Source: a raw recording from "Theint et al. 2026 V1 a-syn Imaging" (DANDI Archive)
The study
Lewy body dementias involve alpha-synuclein aggregates in cortical neurons and impaired visual perception. The authors inject primary visual cortex (V1) of Thy1-jRGECO1a mice with alpha-synuclein pre-formed fibrils, which seed aggregates, or a control solution, and image the awake mice through a cranial window over the following months, with and without visual stimuli.

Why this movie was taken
It is one of many recordings made to compare neuronal activity between groups and over time. Mouse 432, awake and head-fixed, faces a black screen 3 months after injection; the file does not say which injection it had. Upper layers of V1, depth not given. jRGECO1a, a red calcium indicator, brightens in neurons and their processes when they fire; aggregates are not reported. Left: fluorescence. Right: same field, rise above each pixel's 30th percentile in this clip, black 0% to white +99%, smoothed, dim pixels damped; faint flickering grain is photon noise. Clip 0 to 59.6 s, 150 frames 0.4 s apart, each averaging 4 raw frames (10 Hz), so brief events are blurred; excerpt of a 3000-frame recording. 1.1 µm per pixel, each panel about 410 µm wide. Frames were aligned sideways; motion in depth remains and bleaching is uncorrected. The picture may be rotated or mirrored.

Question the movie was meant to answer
Without visual stimulation, which cells or processes change in brightness, when, how often, and separately or together?

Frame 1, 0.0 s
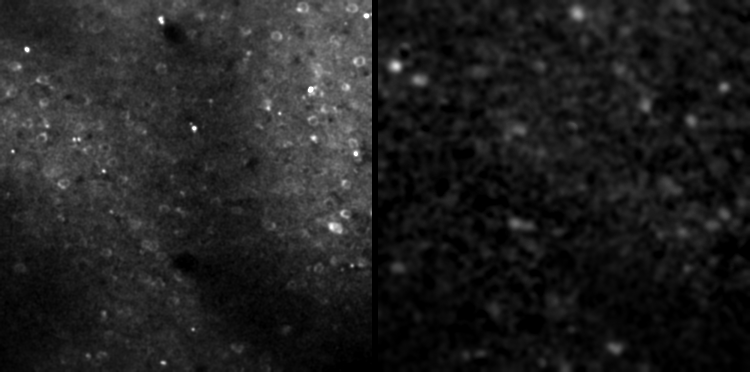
These are excitatory neurons in the upper layers of visual cortex, embedded in a felt of their own dendrites and axons. Many cell bodies appear as rings because jRGECO1a fills the cytoplasm and is largely kept out of the nucleus; the haze between them is mostly unresolved neurites. The round dark gaps are probably vessels cut across, and the broad dim bands probably lie in the shadow of vessels nearer the surface.

When a neuron fires, calcium enters through voltage-gated channels, binds the indicator and brightens the cell, then is pumped out over some hundreds of milliseconds or longer. With only a black screen, firing should reflect recurrent cortical input and the animal's internal state. The study asks whether seeded alpha-synuclein aggregates alter such activity, but this mouse's injection is not stated.

At this moment only a handful of scattered sites stand out, several matching ringed somata, the strongest near one edge with a weaker neighbour. The neuropil is already raised, by roughly 7%, so the clip opens during a phase of shared drive. The brightest compact spots mostly show no matching rise. They are probably indicator stored in lysosomes, which is known in Thy1-jRGECO1a mice (PMC6181368), though lipofuscin is possible. One frame cannot show whether the raised cells are starting or ending a transient.

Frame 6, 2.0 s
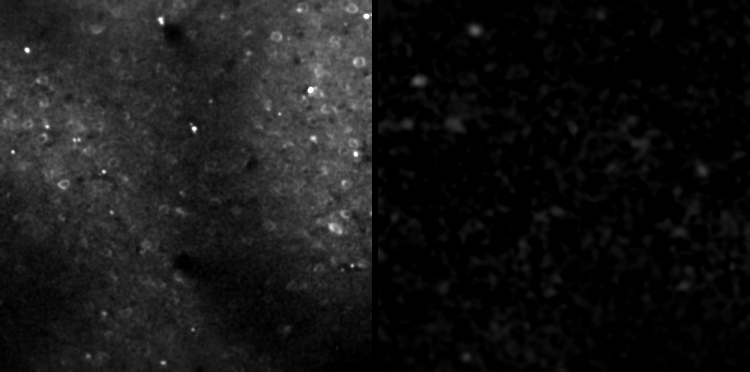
A partly shared burst builds in the local network and then dies away. The neuropil, already raised at the start, peaks at 0.8 s as several somata in one neighbourhood rise together with it, with a few weaker sites elsewhere. This probably reflects recurrent excitation or a momentary shift in internal state. The neuropil falls by about half over the next 0.4 s and is near baseline by 2.0 s. Because this dip is so widespread, a small shift in depth may contribute, although the anatomy stays much the same.

Individual neurons keep different time courses. The strongest cell at the start loses half its signal within 0.4 s, so it was ending a transient. Its weaker neighbour stays raised through all 2 s, dimming during the burst and brightening again after it, which suggests repeated firing. A soma in the other cell-rich region peaks at 0.4 s, before the burst. Another ringed soma rises around 1.2 s and remains raised, so some cells fire outside the shared event. The compact bright spots mostly stay unchanged.

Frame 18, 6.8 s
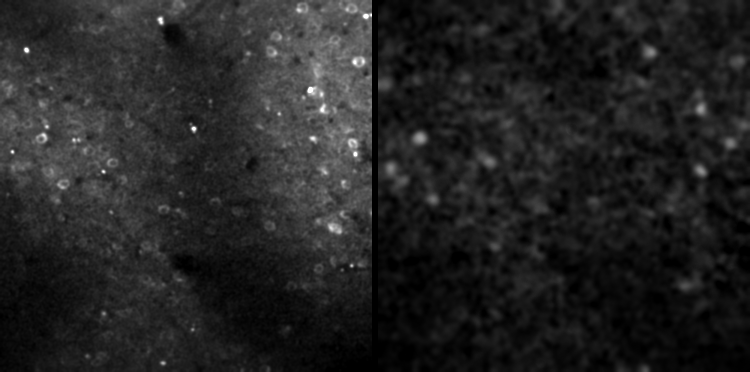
The network now fires mainly cell by cell, with membership changing from moment to moment, before more neurons join in at the end. Different ringed somata brighten across most samples and usually fade within 0.8 s, consistent with brief firing. One soma peaks at 3.6 s, falls near baseline at 4.4 s and is raised again from 4.8 to 5.6 s, evidence of at least two separate firing episodes. Another is strong at 6.0 s and largely gone by 6.8 s. The soma that stayed raised through the opening burst fires more strongly at 2.4 s, fades by 3.6 s and returns around 4.0 to 4.4 s.

The neuropil rises mildly at 2.8 s, falls by 3.6 s, rises again at 4.0 s with many scattered somata, and climbs from 6.4 s to a broad peak at 6.8 s alongside several somata in both cell-rich regions. This probably reflects surges of shared synaptic drive recruiting only some cells, though movement in depth could contribute to so broad a change. At 6.0 s a soma beside a compact bright spot lights up while the spot barely changes, supporting the view that such spots do not report firing.

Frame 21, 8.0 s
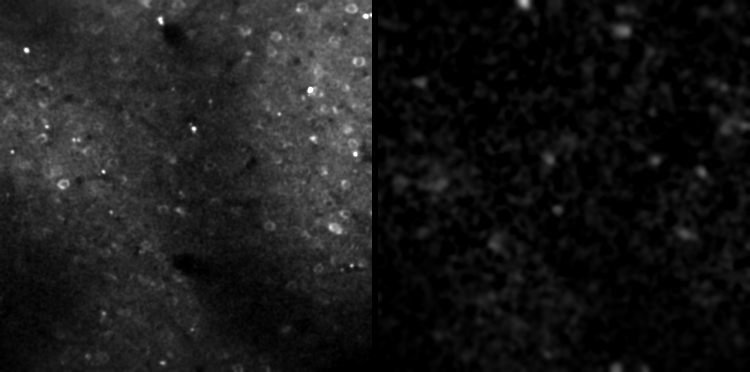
The shared rise in drive proves short-lived: the neuropil subsides from 6.8 to 7.6 s and stays low at 8.0 s, while individual neurons peak at different times. One soma, only weakly raised at 6.8 s, fires strongly at 7.2 s, drops steeply by 7.6 s and is near baseline at 8.0 s. It was probably recruited by the same wave, and a brief spike burst would explain so large and short a transient.

Also at 7.2 s, a thin process brightens beside a moderately raised ringed soma, then fades within 0.4 s. It may be that neuron's dendrite, carrying calcium as spikes back-propagate, though brief movement in depth could also expose it.

In the other cell-rich region, one soma stays raised through 7.6 s, while a neighbour peaks then; both weaken by 8.0 s. At 8.0 s another soma has strengthened at the field edge and several weaker sites appear, so scattered activity continues as the neuropil quiets.

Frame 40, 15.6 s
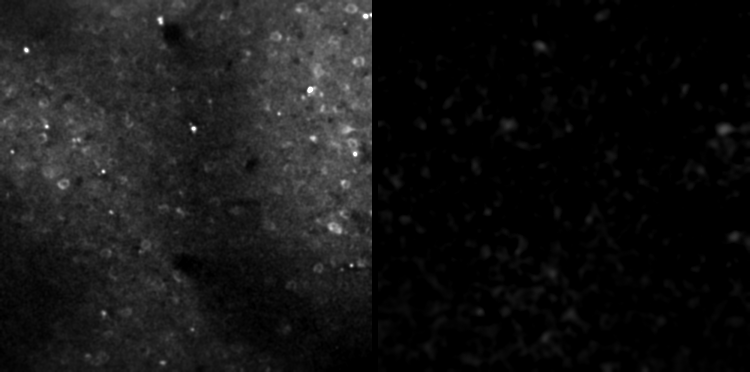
The local network swings between shared drive and sparse firing, then falls quiet. The neuropil rises broadly at 9.2 s with several somata, eases by 10.4 s, is near baseline at 11.2 s, rises again at 12.0 s, mainly in one cell-rich region, and has gone by 12.4 s.

The strongest firing does not coincide with a neuropil wave. A ringed soma, raised briefly around 9.6 s, flares at 13.6 s and stays at or near the top of the scale until 14.8 s over quiet neuropil, then is near baseline at 15.6 s. In Thy1-jRGECO1a mice the signal halves in under 0.2 s (PMC6181368), so so long a plateau needs sustained or repeated spike bursts. It is not alone: a fainter soma about 84 µm away and two distant ones are raised from 13.6 to about 14.4 s or longer, so a small ensemble probably shares an input too sparse to light the neuropil.

Adjacent neurons overlap only partly: two are raised around 10.0 to 10.4 s, a third at 12.0 s, suggesting separate thresholds. Another soma peaks around 8.4, 10.0, 10.8 and 14.8 s with low samples between, so it fires repeatedly.

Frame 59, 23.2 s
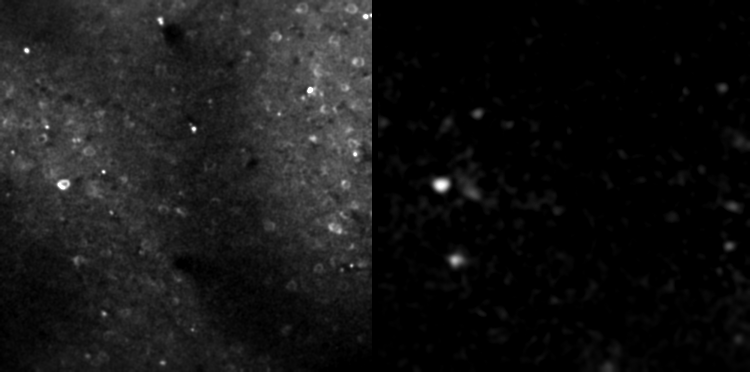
The local network stays in its lull until 17.2 s, passes through two weak shared rises, quiets and then fires sparsely again. Isolated somata brighten at 16.8 s. At 17.6 s one soma fires strongly with a neighbour, and by 19.2 s many somata rise with the neuropil, including a ring in the dim region between the cell-rich areas. The neuropil sinks at 20.0 s and rises again at 20.4 s, when a different set of somata is raised; most have faded by 20.8 s. Such a change of members suits brief surges of shared drive that recruit different cells. At 22.0 s the neuropil is faintly raised with few distinct somata, so weak drive, or a shift in depth, need not mean strong firing.

At 22.8 and 23.2 s two neurons fire over quiet neuropil: the soma that fired so strongly from 13.6 to 14.8 s, again off the scale, and the fainter one that accompanied it. Both were also raised at 20.4 s and near baseline at 22.0 s, whereas only the brighter is raised at 18.0 s, so they overlap often but not always. An elongated patch beside the brighter soma is raised at 19.2 s and from 22.4 s. Because that soma was low at 19.2 s, the patch probably belongs to another neuron or to passing neurites.

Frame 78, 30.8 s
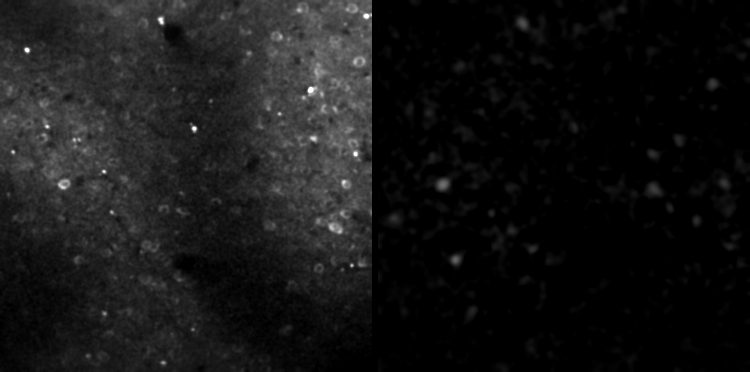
Two neurons about 84 µm apart keep returning to activity together, with a looser link to the wider network. The pair that fired at 23.2 s is near baseline by 24.0 s; the brighter soma then fires again alone at 24.4 s. Both are low at 25.6 s, raised together at 26.8 and 27.2 s, low by 29.6 s, and moderately raised at 30.8 s. This repeated overlap suggests shared input, with additional firing in the brighter cell, though depth movement could add to their covariation. The elongated patch is gone at 24.4 s while that soma is bright, which supports its belonging to other neurites.

Other neurons follow their own timing. A soma in the other cell-rich region flares off the scale at 26.0 s and is gone by 26.8 s, a short intense burst. The neuropil rises mildly with the pair at 26.8 s, then more broadly at 27.6 s as a different ensemble joins, while the fainter cell of the pair stays weakly raised. This shared drive eases through 28.4 s and nearly everything subsides by 29.6 s. At 30.4 s the field reaches a deep, almost silent low, before scattered, weaker activity resumes at 30.8 s.

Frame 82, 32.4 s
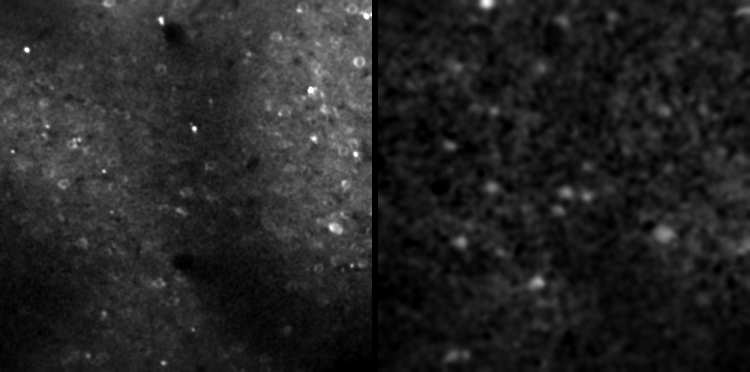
Scattered firing thins out, and then the tissue probably shifts in depth, so the broad rise at 32.4 s cannot be read simply as a network burst. Most somata raised at 30.8 s weaken by 31.2 s and are near baseline by 31.6 s, consistent with brief, separate firing episodes.

A faint site at the lower border of one cell-rich region brightens at 31.6 s with its nearby neuropil and is weakening at 32.0 s. Because this precedes the field-wide change, local synaptic drive probably made a neuron there fire. The much brighter pair of somata close by changes little.

At 32.4 s, neuropil and many somata rise together, but the anatomy changes too: several compact spots that do not track firing dim, and some rings fade while others appear. The new peak in this neighbourhood lies about a soma's width from the one at 31.6 s, so it is probably another cell. Animal movement may have displaced the cortex. Shared activity could accompany it, since movement can accompany arousal in awake mice, but newly bright somata may simply have entered focus.

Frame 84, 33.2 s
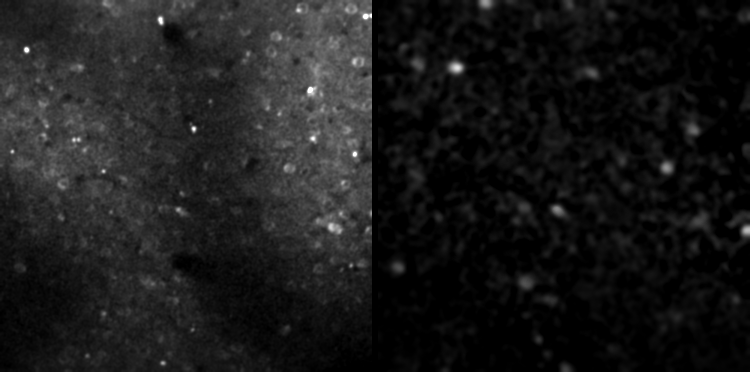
The broad rise collapses within 0.8 s, leaving scattered bright neurons over quiet neuropil, but tissue movement still complicates the reading. The neuropil falls at 32.8 s and is near baseline by 33.2 s. Several rings visible in the dim region at 32.4 s are gone, while other rings and fine dark branches, probably small vessels, have become clearer. The cortex therefore has probably moved on to another depth, and sharply new sites may be cells entering focus.

Within one cell-rich region, two neighbouring sites brighten at 32.8 s. The ringed soma remains raised at 33.2 s while its neighbour weakens, which could reflect firing episodes of different duration.

In the other cell-rich region, an elongated patch that was quiet at 32.8 s lights up strongly at 33.2 s, and another site rises at the field edge. These could be newly firing cells or newly exposed ones. An elongated structure in the dim region stays raised throughout and outlasts the broad wave, so its signal does not simply follow the neuropil.

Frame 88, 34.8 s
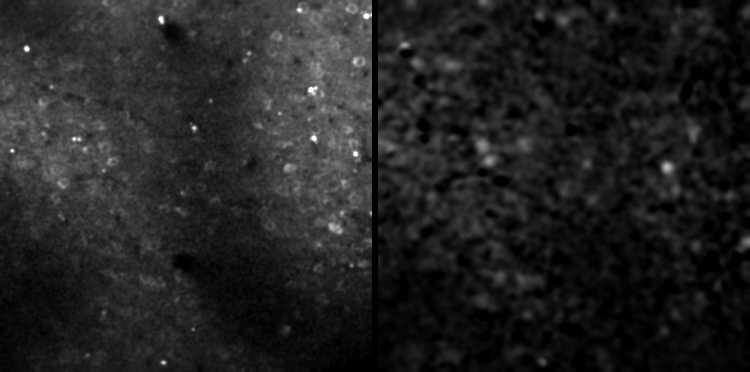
The network sinks to a brief low and then climbs into another broad rise, with the tissue still unsteady. At 33.6 s the neuropil is near baseline and most sites raised at 33.2 s have faded. The elongated patch in one cell-rich region decays over about 0.8 s, and the structure in the dim region is gone by 34.0 s. Stepwise fading fits calcium clearing after a short spike burst, though cells drifting out of focus would look similar.

One ringed soma in the other cell-rich region is raised at 33.2, 34.0 and 34.8 s, strongest at 34.0 s, and low at 33.6 and 34.4 s. This could be repeated firing, but such rapid alternation may also reflect depth movement, since the field blurs at 34.4 s.

The neuropil climbs from 34.0 s and by 34.8 s is raised across the field, most in the first cell-rich region, where two adjacent sites, one matching a ringed soma, brighten together. Shared input could recruit them, but a compact spot elsewhere now resolves into several points and another shows a paired bright and dark edge, so displacement probably contributes.

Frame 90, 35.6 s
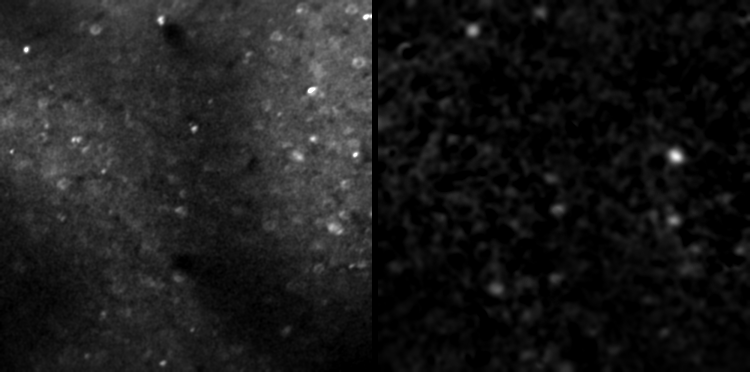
The shared rise ends, and activity narrows to a few cells as the tissue probably moves back part of the way in depth. The adjacent pair in the first cell-rich region stays raised at 35.2 s, joined by another nearby site, but all three are near baseline at 35.6 s, and the neuropil has dropped by more than half. Calcium clearance could contribute, but so broad a drop within 0.4 s coincides with altered anatomy: the compact spot that had resolved into several points merges again, a neighbouring spot dims, and several rings fade.

In the other cell-rich region, the soma raised at 34.8 s weakens at 35.2 s as an adjacent one rises; by 35.6 s the first is near baseline and the second is brightly filled. Because both are visible at 35.2 s, these are probably separate neurons firing in succession, not one displaced cell, although focus may exaggerate the second's rise. The ring bright near the field edge at 35.6 s was already raised at 35.2 s, and it also brightened early in the clip when the tissue was steadier, so it is probably firing.

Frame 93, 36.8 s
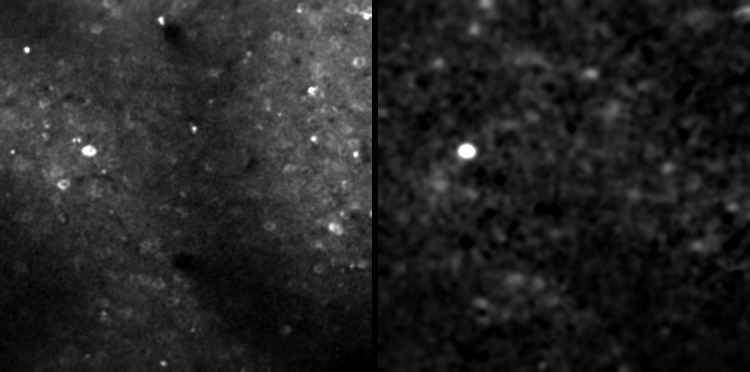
One neuron fires strongly as another broad rise in drive builds. Beside the paired compact spots in one cell-rich region, a soma near baseline at 36.0 s is clearly raised at 36.4 s and brilliant at 36.8 s, exceeding the top of the scale. A sustained or repeated spike burst would load it with calcium over about 0.8 s. The tissue has probably shifted again, because a compact spot in the other region splits into several points at 36.4 s, but it looks much the same at 36.8 s, so the soma's further rise is probably firing. A fainter soma in the same neighbourhood is raised at 36.4 s and weaker by 36.8 s, while the ringed soma next to it is only beginning to rise, so near neighbours overlap only partly.

The neuropil climbs across the field from 36.0 s to one of its highest levels at 36.8 s, which suggests shared drive, though depth movement may inflate it. In the other region, the soma bright at 35.6 s fades at 36.0 s while an adjacent site appears, peaks around 36.4 s and weakens. Two somata farther away brighten at 36.0 s, then give way to diffuse signal. Depth movement may exaggerate these briefer changes.

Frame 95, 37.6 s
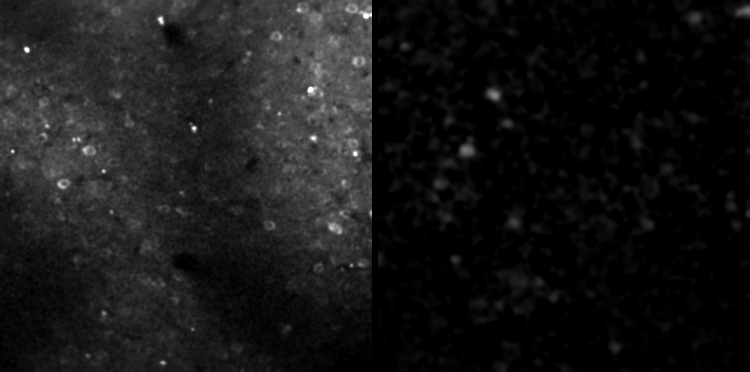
The strong firing ends and calcium clears, while a neighbouring neuron fires in its wake. The soma that was brilliant at 36.8 s is still strongly raised at 37.2 s and only modestly so at 37.6 s. It remains in view as a sharp ring, its darker nucleus clear again, so its dimming probably reflects calcium extrusion after the burst rather than loss of focus.

Its ringed neighbour, only weakly raised at 36.8 s, brightens strongly at 37.2 s and is nearly back to baseline by 37.6 s, a briefer episode. This staggered timing could reflect shared input with different thresholds; it does not show that one cell drives the other. A third soma in the same region rises weakly at 37.2 s and more by 37.6 s.

The neuropil falls field-wide at 37.6 s. Synaptic drive may have waned, but many rings sharpen and a split compact spot in the other region merges beside a newly clear ring, so another depth shift probably contributes.

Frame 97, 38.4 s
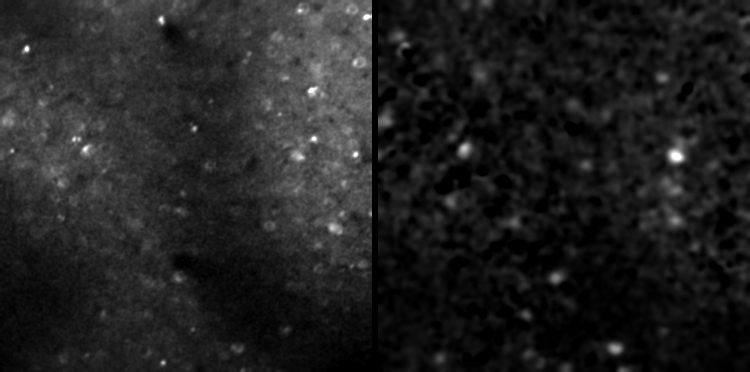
The neuron beside the paired compact spots fires again as broad drive returns. Its soma, only modestly raised at 37.6 s, is brilliant and filled at 38.0 s, probably from a second spike burst about 1.2 s after the first. The tissue has moved by 38.0 s, but the ring was in view just before and after, so focus alone is unlikely to explain so large a jump. The ringed neighbour stays low and the third soma fades, so this burst is not shared locally.

In the other cell-rich region, a different soma rises moderately at 38.0 s and strongly by 38.4 s; a second below it is raised about equally at both times, so they overlap without matching.

The neuropil jumps from baseline at 37.6 s and is still climbing at 38.4 s, but by then many rings have blurred or vanished and some compact spots have changed shape, so depth has probably shifted strongly. This may exaggerate the first soma's decline and expose newly bright somata elsewhere, including one beside the lower vessel shadow.

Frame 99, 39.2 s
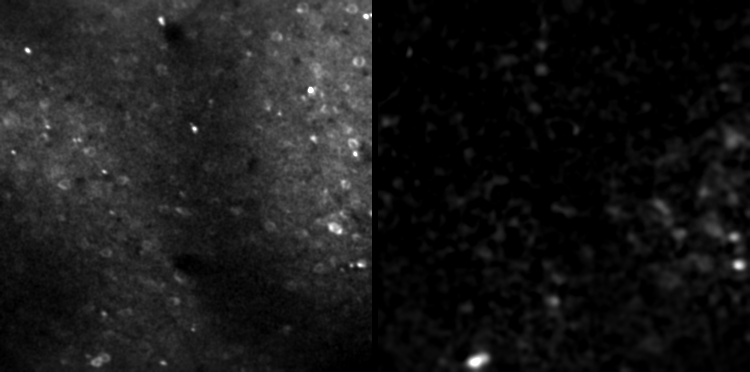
The two strongest neurons fall silent or leave focus, and other neurons fire as the shared drive peaks and collapses. The soma beside the paired compact spots and the bright one in the other cell-rich region both drop close to the neuropil level by 38.8 s. Calcium clearance may contribute, but the second soma also disappears from the fluorescence while many rings sharpen, so the tissue has probably shifted in depth again.

Near the field edge, a two-lobed soma or adjoining pair is only weakly raised at 38.8 s and brilliant at 39.2 s. Because the surrounding anatomy changes less over this step, a spike burst is likely, though focus may add to it.

The neuropil reaches a broad peak at 38.8 s and is near baseline across most of the field by 39.2 s, with patchy signal left in the second cell-rich region. There, a small body at the end of a row of compact points flares at 38.8 s and remains bright at 39.2 s. The row was in view before the shift without such a rise, and its other points hardly change, so this is probably a small soma or process firing rather than something newly exposed.

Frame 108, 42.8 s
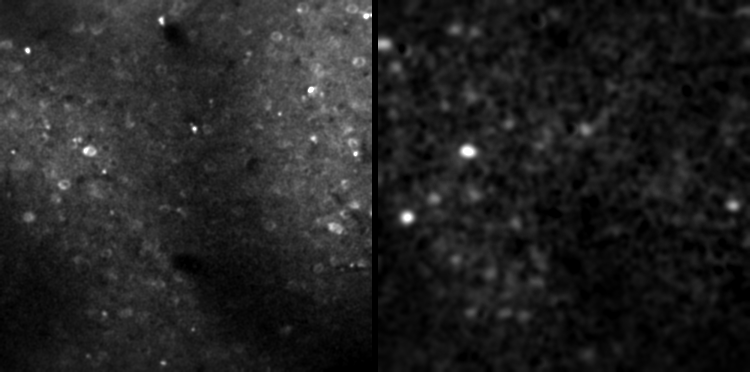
Activity passes from neuron to neuron over quiet neuropil, then broad drive returns. The two-lobed structure is silent by 40.0 s, when three other somata are raised. The one beside a compact spot in the second cell-rich region, which fired from 39.6 s, is near baseline by 40.4 s; the one beside the lower vessel gap weakens more gradually. The third, in the first region, is the ringed soma that fired over quiet neuropil from 13.6 to 14.8 s. It goes off the scale from 40.4 to 41.2 s, with its fainter partner weakly raised at 40.4 and 41.2 s, so the two again share activity. It dims at 41.6 s while its ring stays sharp and rises again at 42.0 s, which points to sustained and then repeated firing.

As it dims, the soma beside the paired compact spots, rising since 41.2 s, goes off the scale from 42.0 to 42.8 s. It is probably the neuron that fired at 36.8 and 38.0 s. Stable anatomy supports firing, and the quiet neuropil suggests selective inputs.

At 42.8 s the neuropil rises broadly. Some rings blur, but the compact landmarks keep their shape, so a large depth shift is unlikely. A newly bright, filled soma bordering the dim area is probably firing, though it could be newly in focus.

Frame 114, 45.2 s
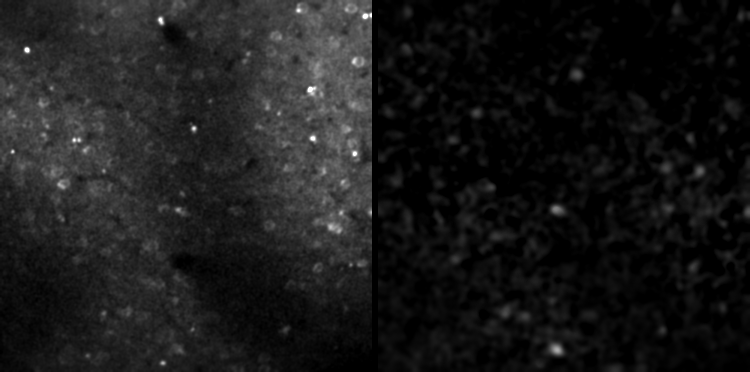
The shared drive peaks at 43.2 s and ends with several neurons firing in a staggered sequence, and the network then quiets. The soma beside the paired compact spots declines from 42.8 s to near baseline at 44.4 s, consistent with calcium clearance after its burst. The soma bordering the dim area stays brilliant at 43.2 s, when a neighbour rises strongly, and both weaken by 43.6 s. Its graded decay favours firing over a focus change. Another soma in that region peaks as these fade, suggesting shared input with different thresholds.

At 43.6 s a small site in the other cell-rich region briefly lights up with a thin process, possibly a dendrite carrying spike-driven calcium.

The neuropil drops by more than half at 44.0 s, lingers weakly and is low by 45.2 s. A small elongated structure in the dim region brightens at 44.4 s, peaks at 44.8 s and dims by 45.2 s. Some rings lose their outline and others appear at 44.8 s, so depth has probably shifted and this structure may be exposed rather than active. A ringed soma near the field edge brightens at 45.2 s, probably firing.

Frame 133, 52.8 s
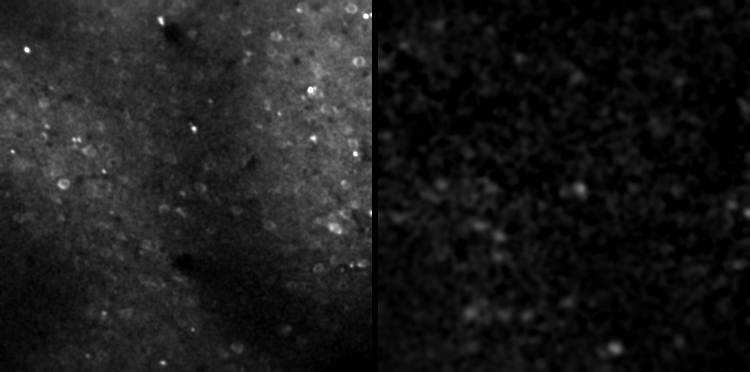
The network goes quiet and then wakes unevenly, with isolated neurons firing before small groups join in. The ringed soma near the field edge is near baseline by 46.4 s, when the neuropil is darkest and only a few small sites remain. Faint neuropil signal returns at 47.6 s without strong somatic firing, which suggests mostly subthreshold input.

At 48.8 s one soma in the area beyond the first cell-rich region fires strongly, and it is near baseline by 50.4 s. Neuropil in that part of the field rises at 50.8 s, when an adjacent soma fires. At 51.6 s both are weakly raised with several neighbours, so these cells may share local input.

The row of compact points stays visible throughout, yet the small body at one end flares only from 50.0 to 50.8 s, as it did around 38.8 s. Its repeat with the row in view supports firing in a small soma or process.

At 52.4 s the soma beside the paired compact spots and its ringed neighbour brighten together for about a sample, so two cells that usually fire at different times can also be recruited jointly. Two ringed somata, one in the dim region and one near the field edge, are raised at 52.8 s.

